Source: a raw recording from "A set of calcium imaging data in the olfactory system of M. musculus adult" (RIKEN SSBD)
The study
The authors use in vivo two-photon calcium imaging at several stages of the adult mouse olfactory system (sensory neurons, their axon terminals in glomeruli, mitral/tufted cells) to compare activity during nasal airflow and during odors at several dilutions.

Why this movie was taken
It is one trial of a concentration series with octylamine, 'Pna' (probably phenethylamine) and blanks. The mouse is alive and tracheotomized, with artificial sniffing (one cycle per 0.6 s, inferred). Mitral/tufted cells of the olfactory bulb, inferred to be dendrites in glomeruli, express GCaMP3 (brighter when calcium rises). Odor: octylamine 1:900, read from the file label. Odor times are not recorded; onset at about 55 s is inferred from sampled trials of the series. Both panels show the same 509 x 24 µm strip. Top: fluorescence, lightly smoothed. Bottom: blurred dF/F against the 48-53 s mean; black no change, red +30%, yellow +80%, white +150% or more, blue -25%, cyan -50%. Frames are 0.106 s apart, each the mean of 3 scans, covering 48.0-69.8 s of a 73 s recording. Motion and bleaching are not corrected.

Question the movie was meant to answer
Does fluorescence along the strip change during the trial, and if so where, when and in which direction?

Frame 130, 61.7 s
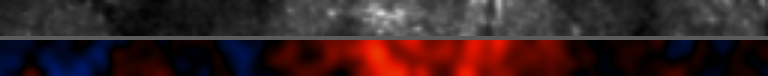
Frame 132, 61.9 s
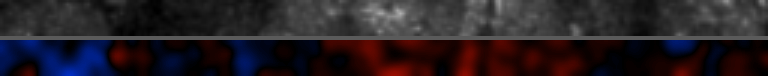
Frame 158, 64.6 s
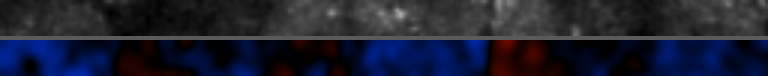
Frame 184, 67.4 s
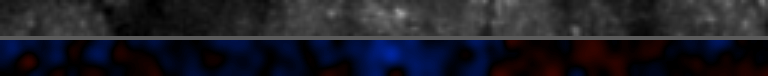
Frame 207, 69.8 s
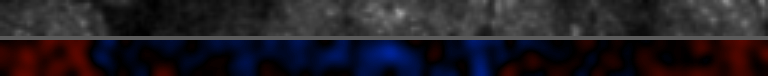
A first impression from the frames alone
Post-odor undershoot follows earlier airflow drive, not odor response size. Seen: the patch beyond the centre responds most (about 120% at peak) yet stays at or above reference after odor. The near end responds far less but falls about 8-10% low. From the notes: the near end and centre beat strongly with airflow before odor, and the patch beyond barely does. Their pre-odor troughs (about 5-9% below reference) nearly match the post-odor level. Inference: the undershoot may be mainly the loss of a standing airflow-driven calcium component, perhaps through adapted sensory neurons, and not an active hyperpolarization of the tufts. The centre fits only partly, because its beat later recovers to about half while its mean stays low; drift or inhibition must be added there.

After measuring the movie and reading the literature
After odor, airflow rhythm stops and calcium drops
In the one octylamine trial available, four of eight patches of a mouse's olfactory bulb stopped pulsing with nasal airflow for a few seconds after the odor, and those same four fell clearly below their earlier calcium level, while the most odor-excited patch, which barely pulsed, did not fall.

The claim rests on one octylamine trial in one mouse. No listed movie repeats it, and the tests that would settle the cause (stopping airflow without odor, imaging sensory axons at odor offset) cannot be run on these files.

Before odor, several patches of mitral/tufted dendrites brighten with every 0.6 s airflow cycle. The near end and centre do so by about 10% in either direction; the patch beyond the centre and the first glomerulus by 2-3%. Octylamine excites all of these, the patch beyond most. Afterwards the near end and centre drop below reference, the first glomerulus stays level and the patch beyond ends above it. The first reader's comparison is real, although the drop goes below the earlier troughs.

The finding did not state that the rhythm itself disappears. In 4 of 8 patches it falls to 13-20% of its earlier size, and those four are the ones that fall clearly below reference; the same patches in the blank never go under 67%. The far end keeps 82%, so airflow continued. Across the eight patches the level follows the lost rhythm (rho -0.95; blank-corrected -0.86), whichever patch is left out, and not odor response (0.05). Each unit of lost rhythm goes with 1.7-2.2 units of lost mean, compatible with a slow indicator losing a pulsed drive. At the near end rhythm and level return together.

Several measurements count against a simple account. The centre remains about 15% low when its rhythm is half restored. Odor strength does not decide which patch loses its rhythm: the dark strip does at 17% mean response, while a patch at 31% and the first glomerulus at 69% do not. The dark strip's response and rhythm are already reduced before the odor ends, which fits inhibition or fast adaptation. In Pna trials the strongly driven strip loses half its rhythm and falls at 2 of 3 dilutions but not the strongest; across 24 Pna patch-trials, blank-corrected level follows neither rhythm nor its loss clearly. The near-end image changes more here than in other trials (correlation 0.70 against 0.94-0.97), so axial shift is not excluded. Slow trends of several percent occur in the blank.

Lateral motion, saturation, repeated frames and display scaling do not explain the pattern. Adapted sensory neurons and bulb inhibition remain unseparated.

The record is silent and the probable source, Iwata 2017, could not be read. The nearest opened paper, PMC13066794, links post-odor suppression to odor responses and bulb circuits. What is left as new is the coincidence of lost airflow rhythm and lowered calcium after odor: a lead to be repeated.

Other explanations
The 60% above is split over sites, so rival 1 overlaps with it.
1. Inhibition, or raised spike threshold, of mitral/tufted cells. For: removes beat and level together; the centre stays low after its beat half recovers; the dark strip loses response and beat before odor offset; PMC13066794 argues for circuit mechanisms. Against: no undershoot in the patch beyond or first glomerulus, which is weak evidence because little standing calcium can be lost there. About 40% as the main site.
2. Undershoot scaling with odor response. Against: rho 0.05; largest responder ends above reference. About 5%.
3. Bleaching, slow drift or focus. For: several-percent trends in the blank (far -9%); near end -4 to -10% in two Pna trials; near-end image correlation falls to 0.70 in this trial (0.94-0.97 in others), so axial change there is not excluded, although selective silencing of tufts would do the same. Against: rhythm lost in selected patches, recovery of near-end rhythm and level. About 12% as main cause, likely a contributor.
4. Airflow stopped. Against: far-end beat kept. About 2%.
5. Beat is motion or haemodynamic. Against: beat-locked lateral shift at most 0.03 px; patch amplitudes repeat over five trials. Axial motion not measured. About 5%.
6. Dark strip reflects scattered light from its neighbours. Possible: its absolute beat and drop are about a third of the near end's. This would reduce the count to 3 of 7.

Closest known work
NEAREST OPENED: PMC13066794 (opened by passages): glomerular M/T dendrite imaging, awake mice; ON and OFF responses anticorrelated, post-odor suppression, circuit mechanisms preferred. Same: post-odor suppression in M/T glomeruli. Left as new: the suppressed patches lose their airflow rhythm, and the drop follows that loss rather than odor response size. No such account in the passages read.
PMC7378796 (opened by passages): no-odor sniff-locking in OSNs and M/T cells, partly mechanosensory. No post-odor loss seen in the passages.
PMC4585128 (opened by passages): 30 s odor habituates later glomerular odor responses through reduced peripheral input, over minutes; airflow beat not tested.
PMC5719977 (opened by passages): Thy1-GCaMP3 mitral cells adapt to background odor; no airflow beat.
PMC3166066 (opened by passages): olfactory-nerve lidocaine left bulb spontaneous firing and respiration locking unchanged in freely breathing rats; counts against a sensory-drive account of baseline, though block was incomplete.
PMC4299258 (Connelly 2015): tried, not in the open collection.

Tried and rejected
Rejected: scaling with odor response (rho 0.05); lateral motion (at most 0.08 native px); stopped airflow; repeated frames (0 identical pairs in 5 movies); saturation (at most 0.6% of pixels).
Could processing have made it? The 3-scan mean lowers a 0.6 s beat by about 5% equally before and after. Percentages depend on the black level, but lost mean over lost beat does not, and ranks hold in the dF/F panel (rho -0.95). The excerpt starts at 48 s and ends at 69.8 s, so the long baseline and full recovery are unseen. The strip is one plane; axial change is not excluded.
Rejected from my own first version: 'strong odor drive in the same glomerulus is required'. The dark strip lost its beat with 17% mean response while b2 at 31% and the first glomerulus at 69% did not.
Pre-odor beat as a general predictor: fails in 24 Pna patch-trials, blank-corrected (rho 0.09). Over 32 patch-trials, blank-corrected level vs beat loss is only -0.47. The rho of -0.98 in 8 strong patch-trials was selected after seeing the data and repeats the same patches. Bin-wise correlations use non-independent bins.
Post level equal to pre-odor trough: not exact, it is lower.

